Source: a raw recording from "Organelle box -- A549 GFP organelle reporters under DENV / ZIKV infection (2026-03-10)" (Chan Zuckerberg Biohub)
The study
Live human lung adenocarcinoma A549 cells, each well carrying one GFP-tagged organelle marker, were imaged in 3D every 6 h on a spinning-disk confocal in two uninfected wells, a Dengue-infected well and a Zika-infected well. The collection allows organelle markers and cell appearance to be compared across these conditions.

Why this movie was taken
It is one uninfected control field (well A2), one of 31 control fields with this marker, alongside 16 Dengue and 16 Zika fields. It was not chosen for what it shows. Left: GFP-tagged H2BC21, a chromatin marker, as a maximum projection that may not span the cells' whole depth (gamma 0.7; the brightest parts can saturate). Right: label-free phase, one plane, reconstructed from brightfield. Scale 0.353 µm per pixel, so each panel is about 210 µm wide. There are only 4 frames, at 0, 6, 12 and 18 h after the first; cells can move, divide or detach unseen between them. Bleaching, drift and focus are uncorrected. Fields of one well may overlap and are not independent replicates.

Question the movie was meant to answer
Without virus, what do the number, position, shape and chromatin appearance of the nuclei, and the cells in phase, look like over 18 h, as a baseline for the infected wells?

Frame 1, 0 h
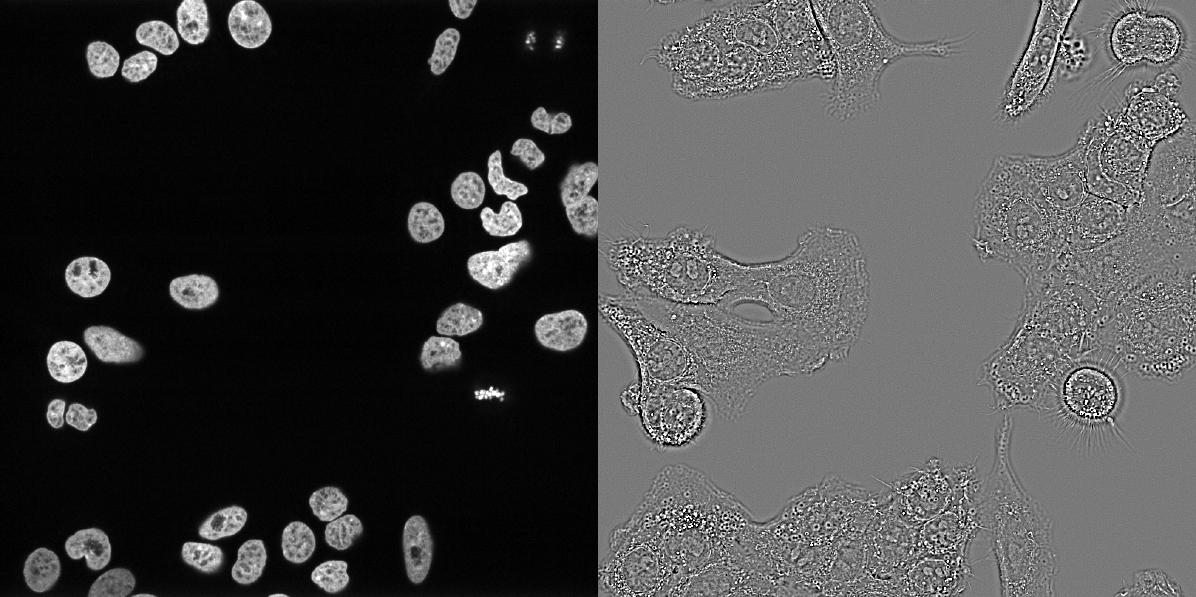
These are A549 lung adenocarcinoma cells, an epithelial line that grows as flat, spreading islands. Histone H2B (H2BC21) is packed with DNA into nucleosomes, so the GFP tag reports where chromatin lies and how densely it is compacted. Interphase chromatin fills the nucleus except where nucleoli and other chromatin-poor regions exclude it; in mitosis it condenses into compact chromosomes. This uninfected field sets the baseline of growth, movement and nuclear shape against which Dengue or Zika effects can be judged.

The culture is subconfluent and proliferating. Nearly 40 nuclei sit in separate islands with bare substrate between them, and several cells extend broad lamellae or thin processes into it. Most nuclei are in interphase, with mottled chromatin and dark nucleolar holes. Two cells are dividing: one, rounded and held by radiating retraction fibres, has its chromosomes in a bright bar, a metaphase plate seen edge-on; another is pinched at its middle, with two separated chromatin masses, so it is in late anaphase or telophase. Those masses together hold only about a seventh of a typical interphase nucleus's signal, so the projection probably misses most of the chromosomes in this tall cell.

Several nuclei are bent, notched, bilobed or budded without any virus, so irregular shape alone cannot indicate infection. Crowding, recent division or the aneuploidy typical of this line could each contribute. A granular body beside the narrow cell near the top has no detectable chromatin signal and is probably the remnant of a dead cell.

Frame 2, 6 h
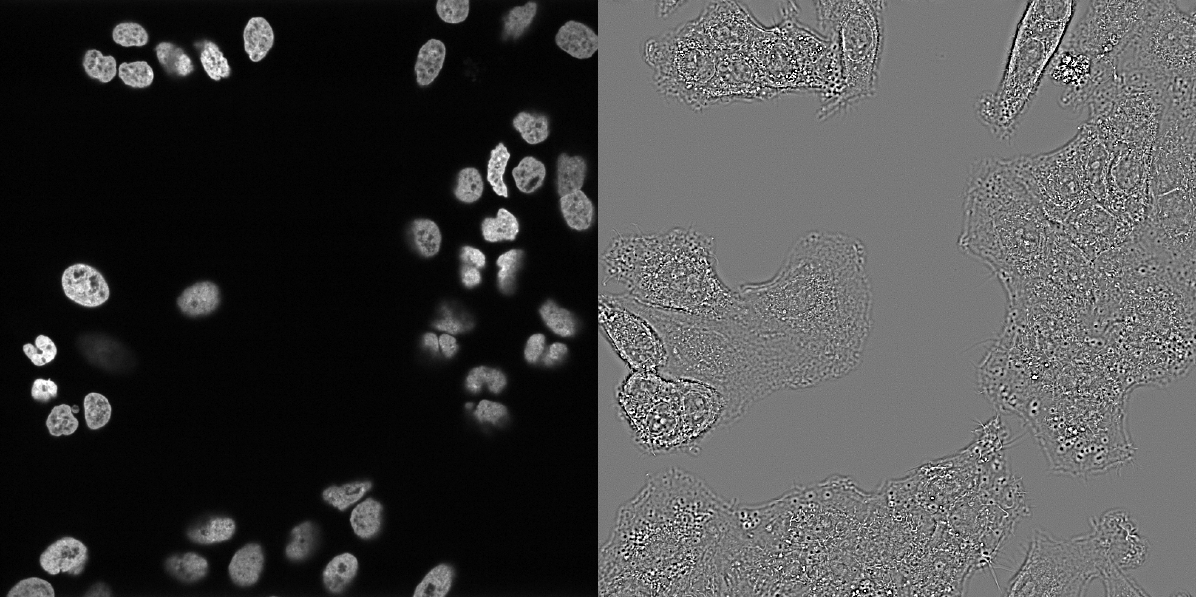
Both dividing cells have finished mitosis and probably returned to interphase. Where the metaphase cell stood, two nuclei with decondensed chromatin, one notched and one with a small body beside it, lie on either side of the old plate under flat cytoplasm; near the top, two separated nuclei probably belong to the anaphase/telophase cell's daughters. Loss of the rounded outlines and radiating fibres shows that the cells have respread, presumably as the integrin adhesions dismantled for mitotic rounding (PMC9106588) re-formed.

Another division went unseen in the left island: two smaller, brighter nuclei replace the large round one, their combined H2B signal nearly equals its own, and a narrow waist in the cytoplasm lies between them. In the right island a large two-lobed chromatin mass has resolved into two nuclei, by division or because overlapping nuclei moved apart. The upper-left island has gained a nucleus, by division or by entry from outside the field. Nuclei now number in the mid-forties.

A small chromatin body, probably a micronucleus, lies beside a lobed nucleus in the left island, where a nucleus carried a bud at 0 h; a missegregated chromosome is another possible source.

Island cells have closed a small gap on the left, while an upper cell has withdrawn its long process. One left-island nucleus is very faint and blurred, more likely out of focus than losing chromatin, since nuclei across the field also dimmed and several are half-blurred.

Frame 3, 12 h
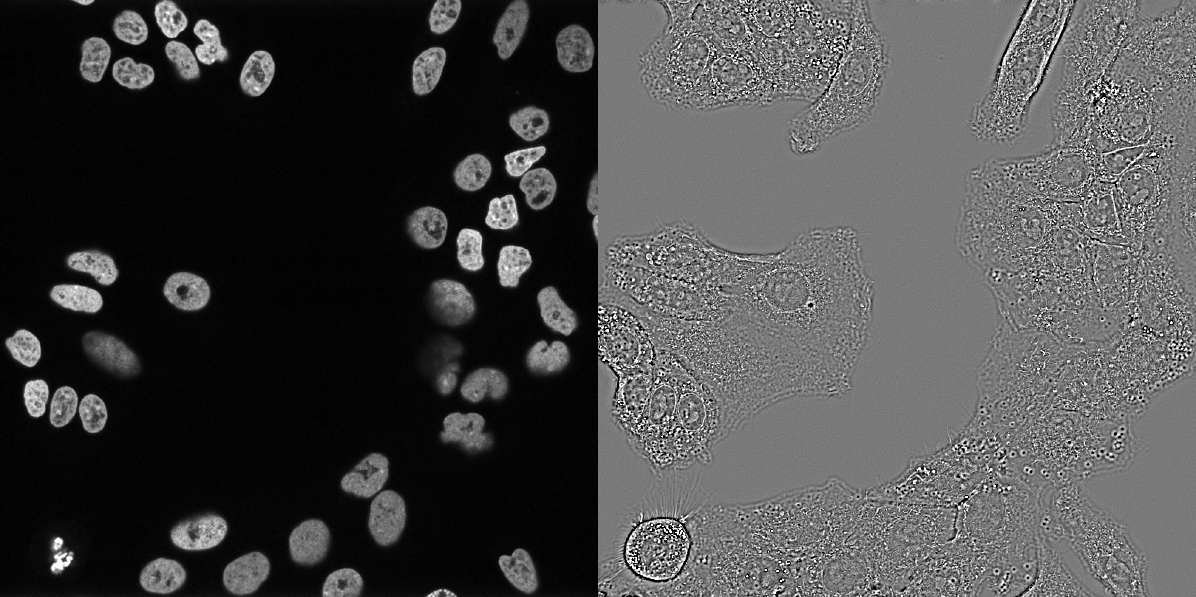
A new cell has entered mitosis while the islands spread and join. At the lower left, a cell stands rounded on radiating retraction fibres where a large interphase nucleus lay at 6 h, and its chromatin is bright, compact clumps. The anchored fibres favour mitosis, probably prometaphase or metaphase with part of the chromosome set outside the projection; the broken clumps leave early apoptosis possible. In the left island, two ovals replace the large round nucleus, probably the daughters of a division missed between frames.

The right and bottom islands now touch, as their cells probably extended lamellae across the narrow gap. Nuclei still number in the mid-forties, births probably being offset by cells leaving the field.

Several nuclei that looked split at 6 h now appear as single rounded or notched bodies, so some of that lobing was probably incomplete depth capture, although others remain genuinely indented. The faint left-island nucleus is brighter, supporting the out-of-focus reading, and the micronucleus is no longer visible.

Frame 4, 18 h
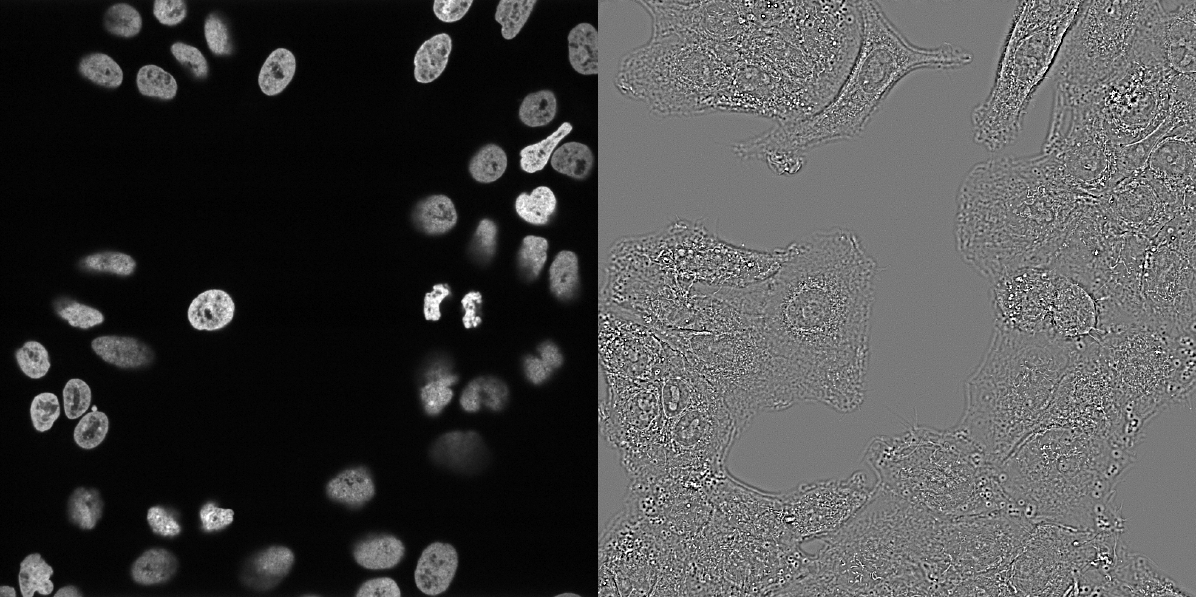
Another cell is completing mitosis, in the right island where a large, pale interphase nucleus lay at 12 h. Its two chromatin masses are about 13 µm apart, bright and still condensed, and phase shows paired rounded bodies with a cleft between them, so this is late anaphase or telophase with cytokinesis under way.

The rounded lower-left cell is gone, replaced by flat, nucleated cytoplasm without debris. It most likely divided and respread, weakening the apoptosis alternative, though its daughters cannot be identified. Two small, bright, irregular nuclei farther along the bottom island are more likely daughters of a neighbour: they flank the place where a large oval nucleus lay at 12 h, and their combined H2B signal about matches its own. That division would have passed entirely between frames.

The left and bottom islands have joined, leaving a smooth concave margin that suggests actomyosin tension. An upper cell has thinned and extended a long process. A wedge-shaped nucleus in the right island has become club-shaped, probably squeezed by crowding, and a small bud or micronucleus adjoins a left-island nucleus.

Nuclei remain in the mid-forties. Half-faded nuclei probably extend beyond the imaged depth. Uninfected cells thus show division and marked nuclear deformation.

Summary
H2BC21-GFP marks chromatin, so it follows A549 cells from loose interphase nuclei to compact mitotic chromosomes, while phase shows rounding, respreading and island growth. At 0 h, one rounded cell on retraction fibres held a metaphase plate and another was in late anaphase or telophase. By 6 h both sites held flat cells with decondensed nuclei, so these divisions appear to have finished. At 12 h a lower-left cell had rounded up with condensed, clumped chromatin, probably in mitosis. By 18 h flat cytoplasm had replaced it, and a right-island cell was in late anaphase or telophase. Other divisions passed between frames: in the left island by 6 h and again by 12 h, and probably in the bottom island by 18 h, each with two nuclei replacing one larger one. Meanwhile cells spread from about 58% to 76% of the field and the islands merged: right with bottom by 12 h, left with bottom by 18 h. Nuclei rose from nearly 40 at 0 h to about 45 from 6 h on. The plateau probably means that cells leaving the field, or falling outside the imaged depth, offset new births.

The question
The movie answers it partly. All four frames show a baseline of mostly oval interphase nuclei with mottled chromatin and nucleolar holes, alongside notched, lobed or squeezed ones. Mitotic cells are rare: two at 0 h, none at 6 h, one probable at 12 h and one at 18 h. Phase shows well-spread cells covering more substrate, without any cell clearly dying or widespread detachment; one granular body near the top, with at most a trace of signal, is probably the remnant of a cell already dead at 0 h. Faint and half-faded nuclei, clearest at 6 and 18 h, show that incomplete depth capture can mimic lobing or chromatin loss. Median nuclear brightness fell by about 30% over 18 h, and by roughly 20 to 40% in three other control fields, so dimming alone is no sign of infection; focus, depth and bleaching could each contribute. Those fields also gained cover, but their nuclear counts kept rising beyond 6 h, so this plateau is not general. Six-hour gaps prevent secure lineage tracking, division rates or exact counts.

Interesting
1. A left-island nucleus carries a bud at 0 h, and small chromatin bodies lie beside nuclei in the same cell group at 6 and 18 h, but none is seen at 12 h. Another small body lies beside a daughter nucleus of the metaphase cell at 6 h. They could be micronuclei or nuclear buds from missegregated chromosomes. I am moderately sure of the bodies, but not that the left-island ones are the same. Full-depth imaging every few minutes, with lamin and centromere labels, would test this.

2. A narrow, thick-edged cell body near the top seems to hold two nuclei that stay close together in every frame. It may be binucleate after failed cytokinesis, or two tightly joined cells that spread poorly. My confidence is low. A membrane label and a larger field would distinguish these.

3. The newly joined left and bottom islands share a smooth concave margin at 18 h. Elsewhere, cells at concave edges assemble actin cables that pull them forward (PMC10482382), and similar tension could act here. I am sure of the shape but only moderately of the cause. Actin and myosin imaging, laser cutting of the edge or myosin inhibition would test it.

